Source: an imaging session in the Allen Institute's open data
# In a resting visual cortex, responses to repeated images falter but changes get through

A mouse learning to report changes in a stream of pictures worked for a quarter of an hour. Its licks grew slower until they came too late to earn water, and it spent most of the remaining time motionless. The pictures kept coming, and 2,672 neurons in its primary visual cortex were recorded throughout.

The cortex turned its responses down by about a fifth, and it also became less steady. It began to swing between bursts and lulls, roughly every three seconds. On one repeated flash in ten, the neurons that normally signalled that picture all but failed together. Yet when the picture changed they almost never failed, even though the mouse usually did nothing about it. Underneath these swings lay a sharp order in depth: a band of cells answered about 25 ms before those 40 µm below or 120 µm above it, and also marked the moment a picture vanished.

## The circuit and the experiment

Primary visual cortex receives the eye's signals through the thalamus. In the textbook circuit they arrive mainly in layer 4 and spread to layers 2/3 and 5, where local excitation, inhibition and the animal's arousal shape the response.

This 110-day-old female carried a fast calcium indicator, jGCaMP8s, concentrated in the cell bodies of excitatory and inhibitory neurons alike. Eight planes, from 39 to 326 µm deep, sampled a column 400 µm wide, each 9.5 times a second. Activity is given as the percentage change in fluorescence (ΔF/F). Because flashes fell at varying moments between samples, average responses can be timed much more finely than that rate suggests.

The task was a training stage of visual change detection. One of eight natural images appeared for 250 ms, followed by 500 ms of grey, and repeated until another image replaced it. A lick 150 to 750 ms after the change earned water. The hour held 4,802 flashes and 321 changes. All measurements below come from this one session; the mechanisms are interpretations.

## 1. The mouse slowed down before it stopped

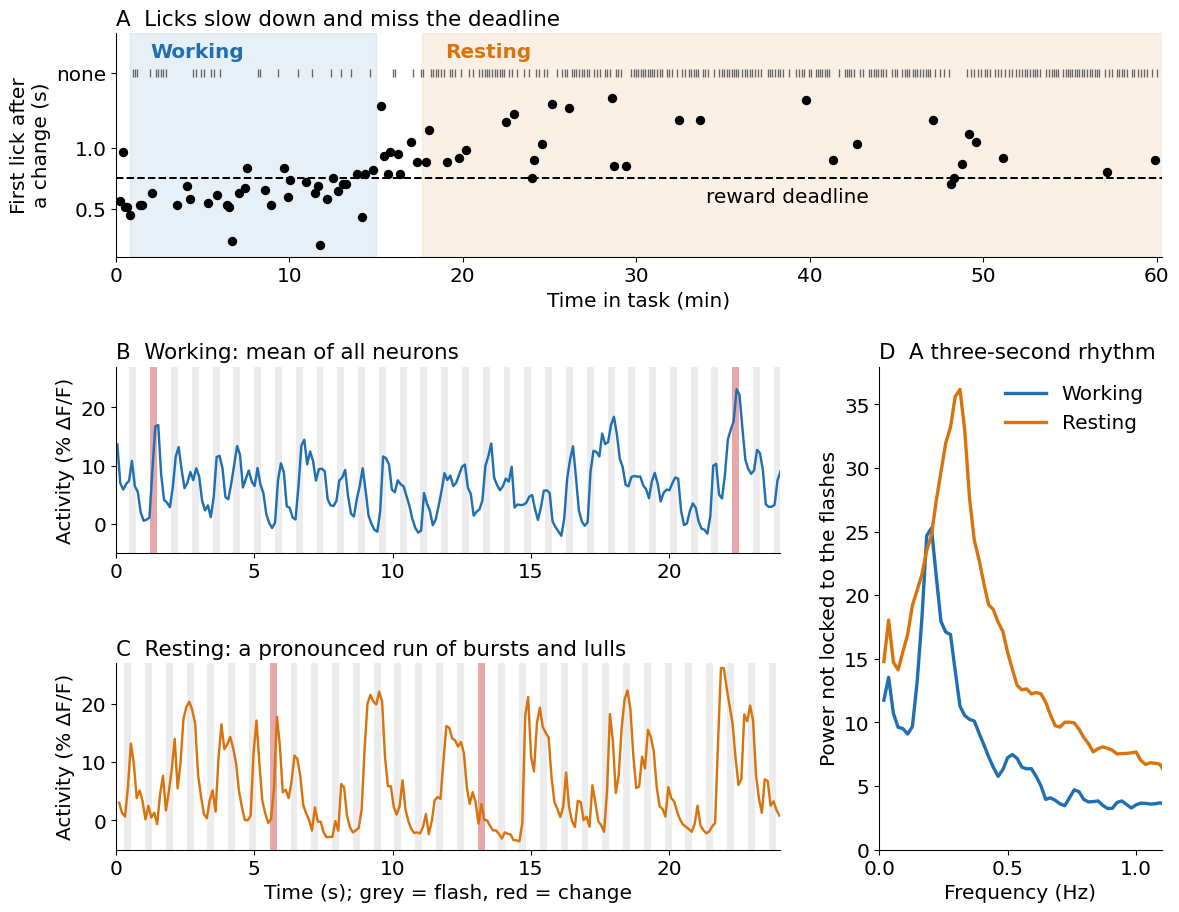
The mouse received 31 of its 32 rewards, five of them free, in the first 15 minutes. I call that period "working", and the time from about minute 18 onward "resting", so the two also differ in elapsed time and movement. Even while working it was a mediocre performer. It licked within 1.5 s of 57% of changes, but also after 35% of comparable repeats.

Its reaction time climbed steadily and crossed the reward deadline at about minute 14 (panel A). The median was 0.63 s while working and 0.98 s at rest. The resting mouse still licked after 29 of 247 changes, or 12%, against 1.7% of repeats, but 26 of those licks were too late. Some apparent misses were therefore slow detections. On trials with a lick, the first movement of the running wheel slipped much less than the lick did, from 0.22 to 0.28 s.

Most of the added delay thus arose after the body had begun to react. My guess is that falling arousal slowed the licks, and the resulting loss of rewards removed the reason to keep trying.

## 2. The resting column swings between bursts and lulls

At rest, activity that was not locked to the pictures doubled in variance and took on a loose rhythm peaking at 0.31 Hz (panels B to D). The working cortex had a smaller peak near 0.2 Hz, which tracked the mouse's own bouts of movement. Lulls, when the column's mean activity sank to about baseline, filled 21% of resting time and 8% of working time. Most lasted a fraction of a second. But 69 resting lulls outlasted a whole flash cycle, the longest reaching 2.3 s, and no working lull did. During lulls, inferred firing events fell to less than a third of their usual rate.

Nearly the whole column took part. Some 95% of neurons followed the common fluctuation with a correlation above 0.1, and just two opposed it as strongly. The sparse cells of layer 1 followed it as closely as the deepest cells, while those at 82 to 126 µm were the most independent. The average correlation between two neurons, apart from their shared picture responses, rose from 0.04 to 0.08.

Movement suspended the lulls. A lull preceded 26% of flashes in the motionless resting mouse, and none of the 269 flashes that came while it briefly stirred. Lulls also preceded 26% of flashes when the working mouse paused, so brief lulls come with stillness itself. The doubled variance and the long lulls belonged to rest alone.

That reversibility argues against a slow decline of the preparation, and the planes drifted by less than 3 µm. Dimming by blood vessels or stray background light also fits poorly. Cell bodies fluctuated twice as much as the surrounding tissue, and the very brightest cells changed proportionally less than typical ones.

Other work has shown that slow cortical fluctuations track task engagement better than perceptual accuracy (Jacobs et al., 2020, Current Biology), and that inhibitory neurons control transitions between active and silent states (Zucca et al., 2017, eLife). The lulls here probably reflect a poorly aroused network that cannot sustain its own firing. Some 80% began in the last 400 ms of the grey gap, as the response to the flash died away. Without pupil or electrical recordings, drowsiness cannot be told from quiet waking.

## 3. Each picture has a small ensemble, which can fail along with the column

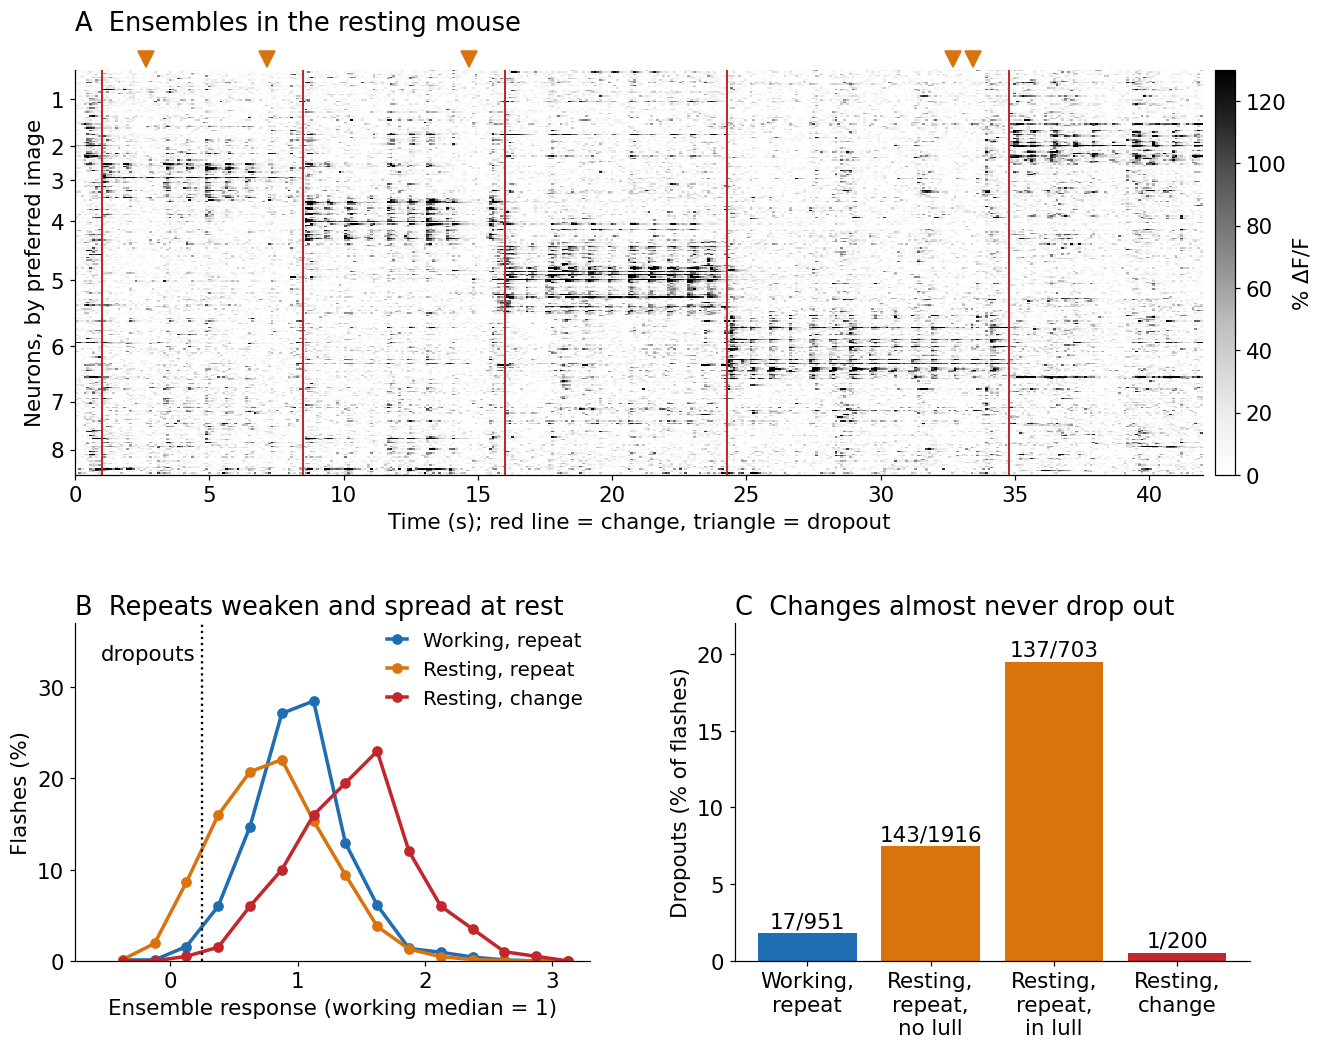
Three quarters of the neurons responded to at least one image, rising from a third at 82 µm to nearly 90% from 247 µm down. Strong responses were much rarer. Each image raised fluorescence by more than 20% in only 3 to 6% of cells, and two thirds of these strong responders did so for just one image. The median neuron produced 4.5 large calcium events a minute, counting those above twice its noise level. Such an event followed a typical repeated flash in 3.6% of neurons, and a change in 8%.

The most selective cells, judged equally across both states, formed ensembles of roughly 15 to 65 neurons per image (panel A). On separate trials from those that identified them, their average response to repeats fell from 1.01 while working to 0.79 at rest, in units of the median working response. It recovered to 1.12 when the resting mouse stirred. The loss was uneven: the best responders of the working period lost a third, while those that led at rest lost nothing. Responses also became less dependable (panel B).

Call it a dropout when an ensemble gives less than a quarter of its typical working response. Dropouts were the low end of a continuous range. They occurred on 1.8% of repeats in the working mouse, leaving aside running, and on 10.7% in the motionless resting mouse. A uniform weakening would have given only 3%, and neurons varying independently 0.4%. The rate stayed near 10% in each third of the resting period, and none of 174 repeats dropped out while the mouse stirred. Its exact size depends on how a response is measured, ranging from 6 to 18%, but it was always at least three times the working rate.

Dropouts were brief, and the next flash typically drew a normal resting response. They were also foreshadowed. When the other neurons in the column were in a lull just before the flash, 19% of repeats dropped out, compared with 7% otherwise (panel C). And the ensemble seldom failed alone. The rest of the column sat at baseline during the picture on about 83% of dropouts, against 12% of other repeats.

A dropout did not erase the picture. The pattern of rises at its onset identified the image on 99% of working repeats, 97% of resting repeats and 75% of dropouts, where chance is one in eight. This argues against closed eyes as the main cause, although eye position was not available. Some visual input still arrives, and what fails may be the local excitation that normally amplifies it. But even the earliest-responding cells kept only a third of their response, so the input from the thalamus may weaken too.

## 4. A change gets through in either state

Only one of 200 changes shown to the motionless resting mouse produced a dropout, and none of the 54 that arrived during a lull. Size is enough to explain this. Ensemble responses to changes scattered about as widely as those to repeats, with standard deviations of 0.48 and 0.44, but around a mean of 1.45 instead of 0.79. A change acted like a fixed extra push that lifted even the weakest responses clear of failure.

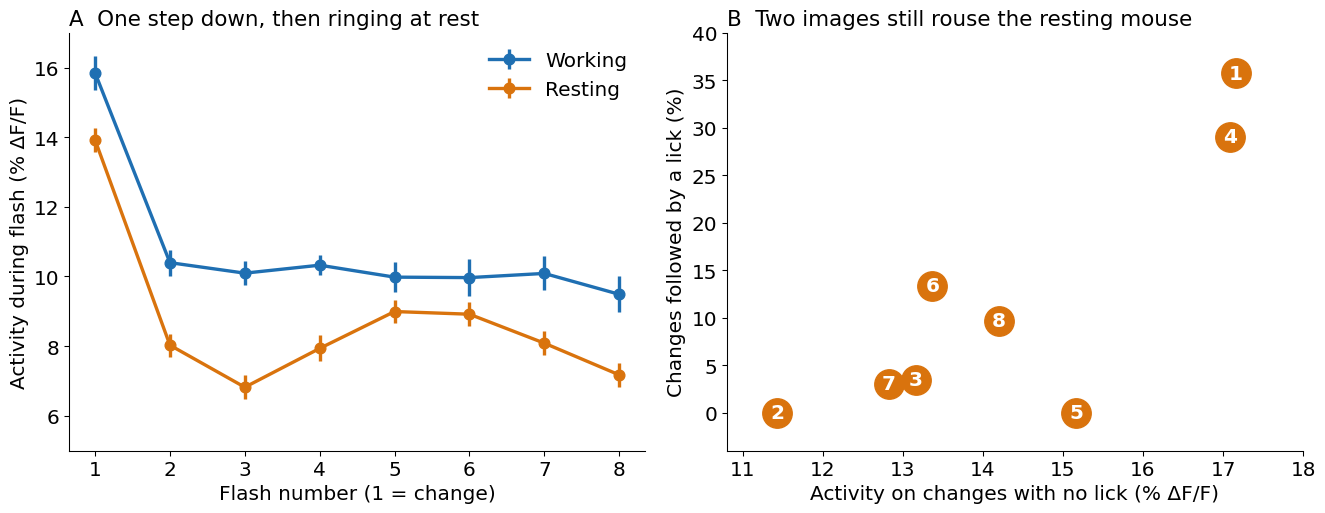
Across the column, the rise in activity evoked by a change was 2.5 times that evoked by a well-repeated image, both working and resting. All eight images showed this advantage. At rest it was about threefold in the planes down to 209 µm, 2.2-fold at 247 µm and 1.9-fold in the deepest plane. Nearly all of it was gone by the second flash (panel A, which shows total activity including the background).

The column's mean could still miss a change, as the second red bar in the resting trace of the first figure shows. The pattern across neurons rarely did. On held-out trials it flagged 93% of changes in the motionless mouse while mistaking 5% of repeats for changes. The change signal therefore needed neither movement nor reward, and the animal's failure to respond was not for lack of information in this cortex.

At rest, a change also appeared to reset the slow rhythm. Activity sank to 6.8% on the third flash, rebounded to 9.0% on the fifth, three seconds after the change, and sank again. The working cortex stayed flat near 10%.

Modelling of this task has shown that synapses weakened by recent use can supply the memory needed to detect a change (Hu et al., 2021, PLoS Computational Biology). That offers one account of both the dropouts and their absence on changes. A repeated picture arrives through weakened synapses and needs help from an active network. A different picture arrives through rested synapses, strong enough to drive its ensemble unaided. Synaptic strength was not measured here, so this remains a hypothesis.

## 5. Two pictures could still rouse the mouse

The resting mouse's occasional licks were far from evenly spread (panel B). Images 1 and 4 made up 24% of changes but drew 19 of the 28 licks that began from a lick-free pause, an imbalance well beyond chance. They had been easy for the working mouse too, drawing licks on 13 of 15 changes against 20 of 43 for the other images.

At rest the column was most active during changes to these two images, even on trials with no lick: about 17% ΔF/F, against 11 to 15% for the others. Part of that lead, however, was present before the picture appeared. For a given image, the ensemble response was about 15% larger on trials that ended in a lick.

A resting animal may respond only when cortical output crosses a raised threshold downstream. The evidence for that is modest. Image 5 was the third strongest and drew no licks, and across eight images the relation falls short of significance (rank correlation 0.68, p = 0.06). Recent fidgeting also predicted licks, and the end of the neural response overlaps the first body movement. Arousal could therefore lie behind both the larger response and the lick.

## 6. A thin band of cells answers first

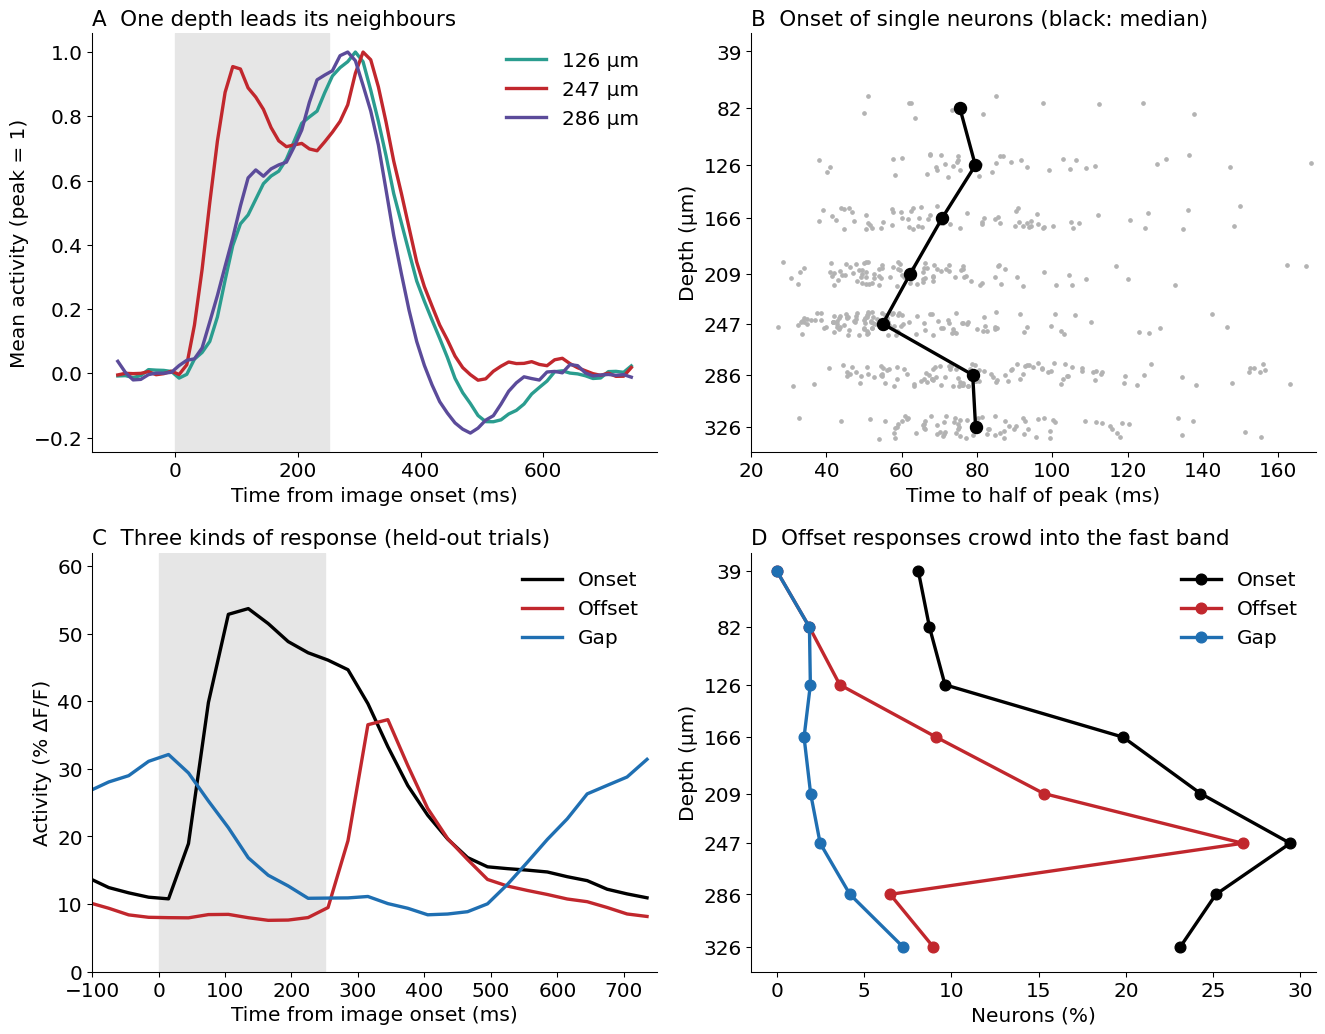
Response timing did not change steadily with depth. Among 563 neurons with strong onset responses, those at 247 µm reached half their peak in a median of 55 ms. Moving upward, the time grew to 62 ms at 209 µm, 71 ms at 166 µm and 80 ms at 126 µm. Moving downward, it jumped to 79 ms within a single step of 39 µm (panels A and B). The absolute times are uncertain by about 25 ms, so the differences matter more.

Each neuron kept its place in this order, with a correlation of 0.97 between separate halves of the trials. The fast band was also the most transient. There, 82% of these neurons were already declining before the picture ended, against about half at 126 and 286 µm.

The planes at 247 and 126 µm were scanned at the same instant, so their difference cannot be a clock error, and it held for all eight images. The step down to 286 µm held for seven. It does depend on timing between scans, and spontaneous activity also lagged there, by 10 to 20 ms. But a clock error would equally delay responses to the picture's disappearance, and these were on time. Neighbouring planes shared almost no cells.

Rest weakened the early response most outside the fast band. Mean activity evoked in the first 200 ms fell by 22% at 247 µm, but by 48% at 126 µm and 38% at 286 µm, leaving a later wave to dominate. The half-rise time of the mean therefore moved only from 50 to 54 ms in the band, but from 88 to 127 ms at 126 µm and from 84 to 104 ms at 286 µm. Individual strongly driven cells slowed by just 2 to 7 ms at all three depths. This would fit a band driven directly by the thalamus, with neighbours that rely on local recruitment, which weakens at rest.

The band behaves like layer 4, but it lies shallower than that layer is usually placed. The cortex may have been compressed under the window, or these may be cells at the base of layer 3 with direct thalamic input. No anatomical marker was available to decide.

## 7. Some neurons mark the end of a picture, others the grey gap

In 296 neurons, 11% of the total, a sharp response followed the disappearance of a picture (panel C). These offset cells crowded into the fast band. They made up 27% of neurons at 247 µm, but 4% at 126 µm and 6.5% at 286 µm (panel D). The contrast survived among cells with matched noise. It is not general responsiveness either, since strong onset responses were almost as common at 286 µm as at 247 µm, 25% against 29%.

Offset responses in the band reached half their peak about 40 ms after the picture ended. They were selective: images 6 and 8 accounted for 217 of the 296 cells. About a third of offset cells also responded strongly to the onset of some other image. The likely explanation is that returning to grey reverses local contrast. A cell that prefers brightening fires when a dark patch disappears, just as it does when a bright patch appears. The images were not available to test this.

A smaller group did something slower: 81 neurons, or 3%, though looser criteria admit two or three times as many. Their activity began to climb about 250 ms after the picture ended, peaked as the next flash arrived, and then fell. These gap cells were most common in the deepest plane, at 7%, compared with about 2% in the upper planes. They ramped in both working and resting states.

Inhibitory neurons of the VIP class are known to ramp between familiar images in this task (Garrett et al., 2020, eLife), and some gap cells may belong to it. But the ramps here depended on what had just been shown. More than half of the gap cells ramped after image 1, and the group's late-gap activity was 26% after that image against 10% after image 6. The ramp was at full size after the first flash of a new image. That suggests a rebound from picture-specific inhibition more than an expectation built up over repeats. Whatever its origin, the grey interval is not blank to this cortex: a few neurons carry a rising trace of the last picture up to the moment the next one arrives.

